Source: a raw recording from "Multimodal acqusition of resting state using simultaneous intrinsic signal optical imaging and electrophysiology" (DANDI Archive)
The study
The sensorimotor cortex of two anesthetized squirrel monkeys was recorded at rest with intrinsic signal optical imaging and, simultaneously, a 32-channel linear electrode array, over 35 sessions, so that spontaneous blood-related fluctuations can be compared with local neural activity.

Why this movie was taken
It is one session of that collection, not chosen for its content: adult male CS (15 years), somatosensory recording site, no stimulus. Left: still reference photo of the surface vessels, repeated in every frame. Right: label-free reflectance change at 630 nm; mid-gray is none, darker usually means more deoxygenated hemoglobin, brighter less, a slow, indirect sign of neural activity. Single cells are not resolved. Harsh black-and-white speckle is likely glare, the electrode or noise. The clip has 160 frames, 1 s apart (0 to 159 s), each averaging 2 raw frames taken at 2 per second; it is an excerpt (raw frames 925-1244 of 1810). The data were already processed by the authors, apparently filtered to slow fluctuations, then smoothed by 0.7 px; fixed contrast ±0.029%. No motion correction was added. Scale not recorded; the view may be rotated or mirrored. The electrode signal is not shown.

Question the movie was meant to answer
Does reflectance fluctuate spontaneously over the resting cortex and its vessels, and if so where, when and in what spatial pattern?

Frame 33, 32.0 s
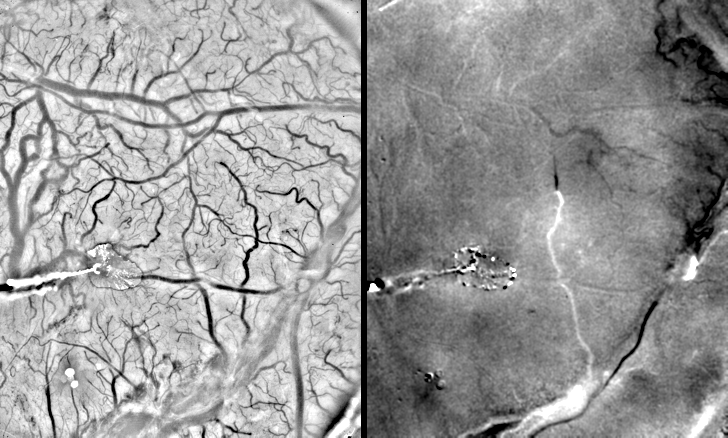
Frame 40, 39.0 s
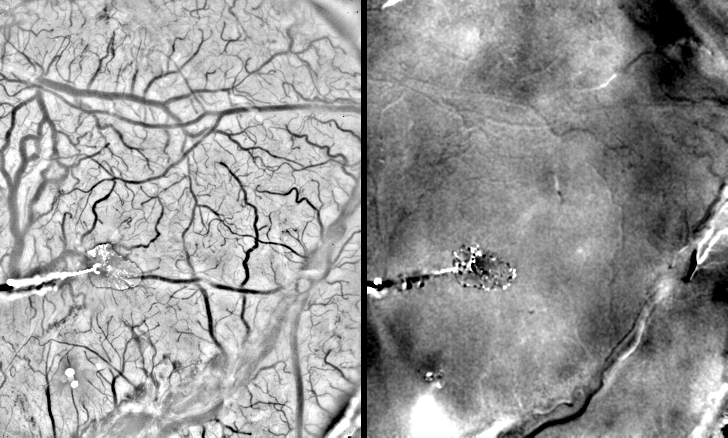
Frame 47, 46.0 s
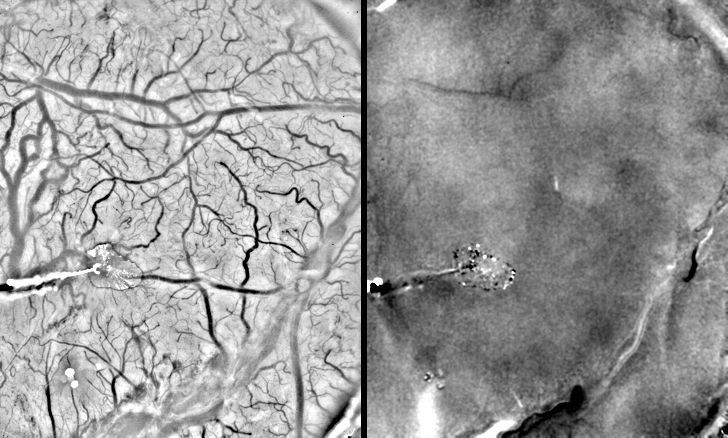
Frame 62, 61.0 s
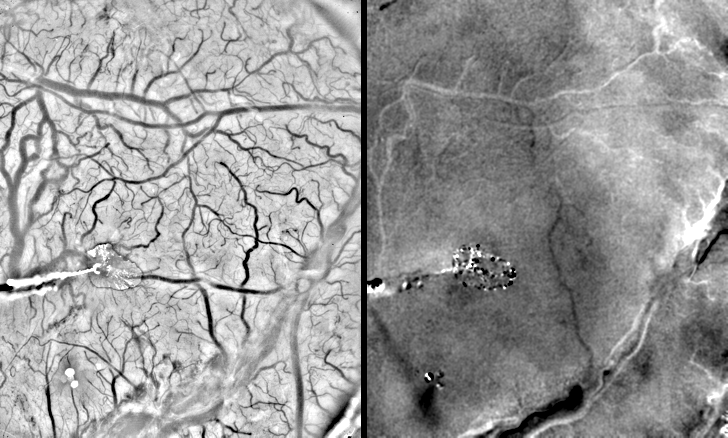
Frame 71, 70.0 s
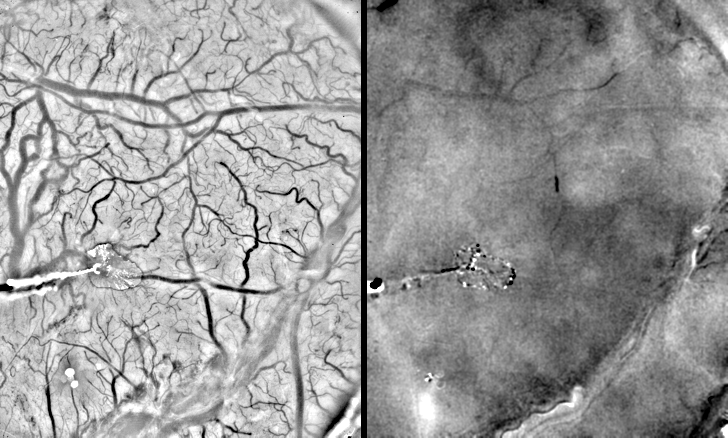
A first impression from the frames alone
A short venous bridge flips between opposite states, as if a flow divide moves back and forth along it. Seen: the tip has some of the strongest non-edge vessel contrast in the movie and takes several distinct states. At 27-32 s the tip and the line above it are dark while the vein below is bright. At 68-81 s the tip is black while nearby tissue changes from deficit to surplus. At 86-92 s it is bright. At 113 s the line above is bright and the vein below dark. At 159 s the line above is dark and the tip and vein are bright. Established: pial veins can be joined by anastomoses, and flow in a bridge between two outlets can be weak or reverse. Inference: the segment links trunk drainage to large-band drainage, and small pressure changes move the stagnation point, so the tip fills from one side or the other. Low flow there would let deoxyhemoglobin build up, which could explain the long black period. Spontaneous switching of venous drainage at rest would be unusual; I do not know of a description in primate cortex. A tributary of different oxygenation or a local diameter change remains possible.

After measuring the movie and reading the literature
Short brain-surface vessel flips brightness against its neighbours
In two of the three recordings of one resting monkey where this vessel could be measured, a short piece of it turned strongly dark or bright, often while the piece below did the opposite; a moving blood-flow divide was proposed, but the moving edges were no more than chance would give and flow was not measured.

A thin surface vessel in this resting monkey cortex links a pial trunk above to a large vessel band below. What drives it is untested: flow direction was not recorded, and the one test of a moving flow divide that the movie allows came out negative.

What is seen is solid. The piece between two side branches (the 'tip') turns strongly black or white, and at several moments the piece just below has the opposite sign. The five states I tabulated match the first reader's description, and the edges lie near branch points in the reference photo. Clear opposition between tip and lower piece fills 41 of 160 frames, and clear agreement 25. Signal profiles across the tip are single central peaks, so image motion is unlikely. Plateaus are clipped by the display.

Of the three other movies of this animal, one repeats it. In 856 the same bridge is the strongest tissue vessel, with 72 opposed frames against 18. In 858 electrode glare prevents a test, and in 850 the bridge is quiet, with higher noise. So this is one vessel in one animal, in two recordings.

The details narrow the first reader's account. The tip does not switch evenly between its neighbours: it follows the line above (r=0.70 and 0.77). Opposition between the two limbs depends on the pair chosen: upper line against lower piece C2 -0.49 (p=0.0045) in this movie but -0.28 (p=0.30) in 856; tip against lower vessel -0.73 (p=0.001) in 856 but -0.30 (p=0.29) here. Averaged over each whole piece, tip and lower piece are nearly uncorrelated (-0.09, -0.06).

Edges sometimes seem to travel along the bridge in either direction. But strong movement windows, 4 of 20 here and 6 of 20 in 856, are not more than two fixed patterns with independent time courses give (p=0.13, 0.12), and two patterns carry 95-96% of the signal. I therefore favour two bodies of blood with different oxygenation meeting at the junctions (45%) over a shifting divide (20%). Greatest amplitude mid-bridge fits the shifting divide better. Wall movement, an arterial bridge and undocumented processing remain possible. Slow filtering leaves few independent cycles in a 160 s excerpt.

Opposed neighbouring vessel segments also occur elsewhere, including in the other monkey, so only the strength here is unusual. The dataset record does not discuss it. The nearest papers are a model of a redundant connecting vessel and reversed arterial collaterals after stroke in rats. Nine searches of the open collection found no description; a tenth was refused. Line scans or Doppler OCT on this vessel would settle it.

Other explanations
1. Shifting drainage divide or seesaw between two outlets (the reader's idea), about 20%. For: amplitude peaks mid-bridge and falls outward; limbs opposed for some pairs (A-C2 in 855, B1-D in 856); single edges look as if they travel, e.g. y 203 to 176 at 93-101 s. Against: the edge-motion test is negative (p 0.13, 0.12; mean R2 p 0.32, 0.12; maximum R2 p 0.07, 0.17); many edge slopes are weak or inconsistent; the tip does not alternate equally between neighbours.
2. Wall diameter or conducted vasomotion ending at junctions, about 15%. For: not resolvable at 3-4 px width, and the signal profile is wider than the reference vessel (3.9 against 2.8 px). Against: one central peak, no wider than C or D (4.2, 4.6 px).
3. Arterial bridge with a watershed, about 12%. Vessel class is uncertain; strong 630 nm contrast only weakly favours a vein.
4. Artefact, about 8%. Motion: profile of the tip is one central peak (PC1 0.90), not paired edges. Glare: none in the reference at the bridge in 855; same vessel, other field position in 856. Processing: a common signal subtracted from all pixels would cancel in vessel-minus-flank values, but pixelwise regression by the authors could create opposite signs and is not documented. Slow filtering leaves few independent cycles and smooth, plug-like changes; two-frame averaging and the 160 s excerpt cannot make a branch-bounded pattern but limit the count of events.

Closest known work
Nearest: PMC9270315 (passages read), a model of a redundant vessel joining two flow branches that can carry no flow, either direction, or oscillate. Same: topology. Differs: theory, 20 micrometre vessels, no brain data.
PMC7067739 (passages read): line scans show reversed flow in rat pial arteriolar collaterals after artery occlusion. Same: surface bridges can reverse. Differs: arterial, stroke, sustained, flow measured.
PMC4332216 (opened): postnatal mouse pial vessels; no passage on reversal found. PMC10519592 (opened): model of arterial collaterals; no match.
Not opened: PMC5622169 (baseline slow flow oscillations in rat pial venules and arterioles, abstract) and PMC11931294 (cortical vein signals in moving mice).
Left as new: only the descriptive pattern, a junction-bounded vessel piece of opposite sign to the rest of its vessel at rest, in one bridge of one animal.

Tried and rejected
- Moving edges as evidence of flow reversal: first taken as support from advective fits, then dropped because two fixed patterns with independent time courses do as well.
- Tip alternating equally between neighbours: rejected; it stays with the upper line.
- Motion artefact: rejected by central profiles.
- Left branch as simple source of the tip: no positive correlation. Branch L2 match in 856 (0.80) not used, too close to the bridge.
- Uniqueness: with bridge, glare and bright bands masked, opposed neighbouring vessel points above 0.005 were 39 of 110 pairs in 855, in 3 clusters all beside the large band. In 856 no pair passed the threshold. At lower relative strength they occur elsewhere: 19 of 600 (858), 20 of 205 (850), 54 of 618 (873, other monkey). So opposed neighbours are not unique; their strength here is unusual.
- 858 as a replicate: rejected because of glare.
- Units: noise of 9e-4 'percent' looks too small for a camera, so values may be fractions. Inference only.

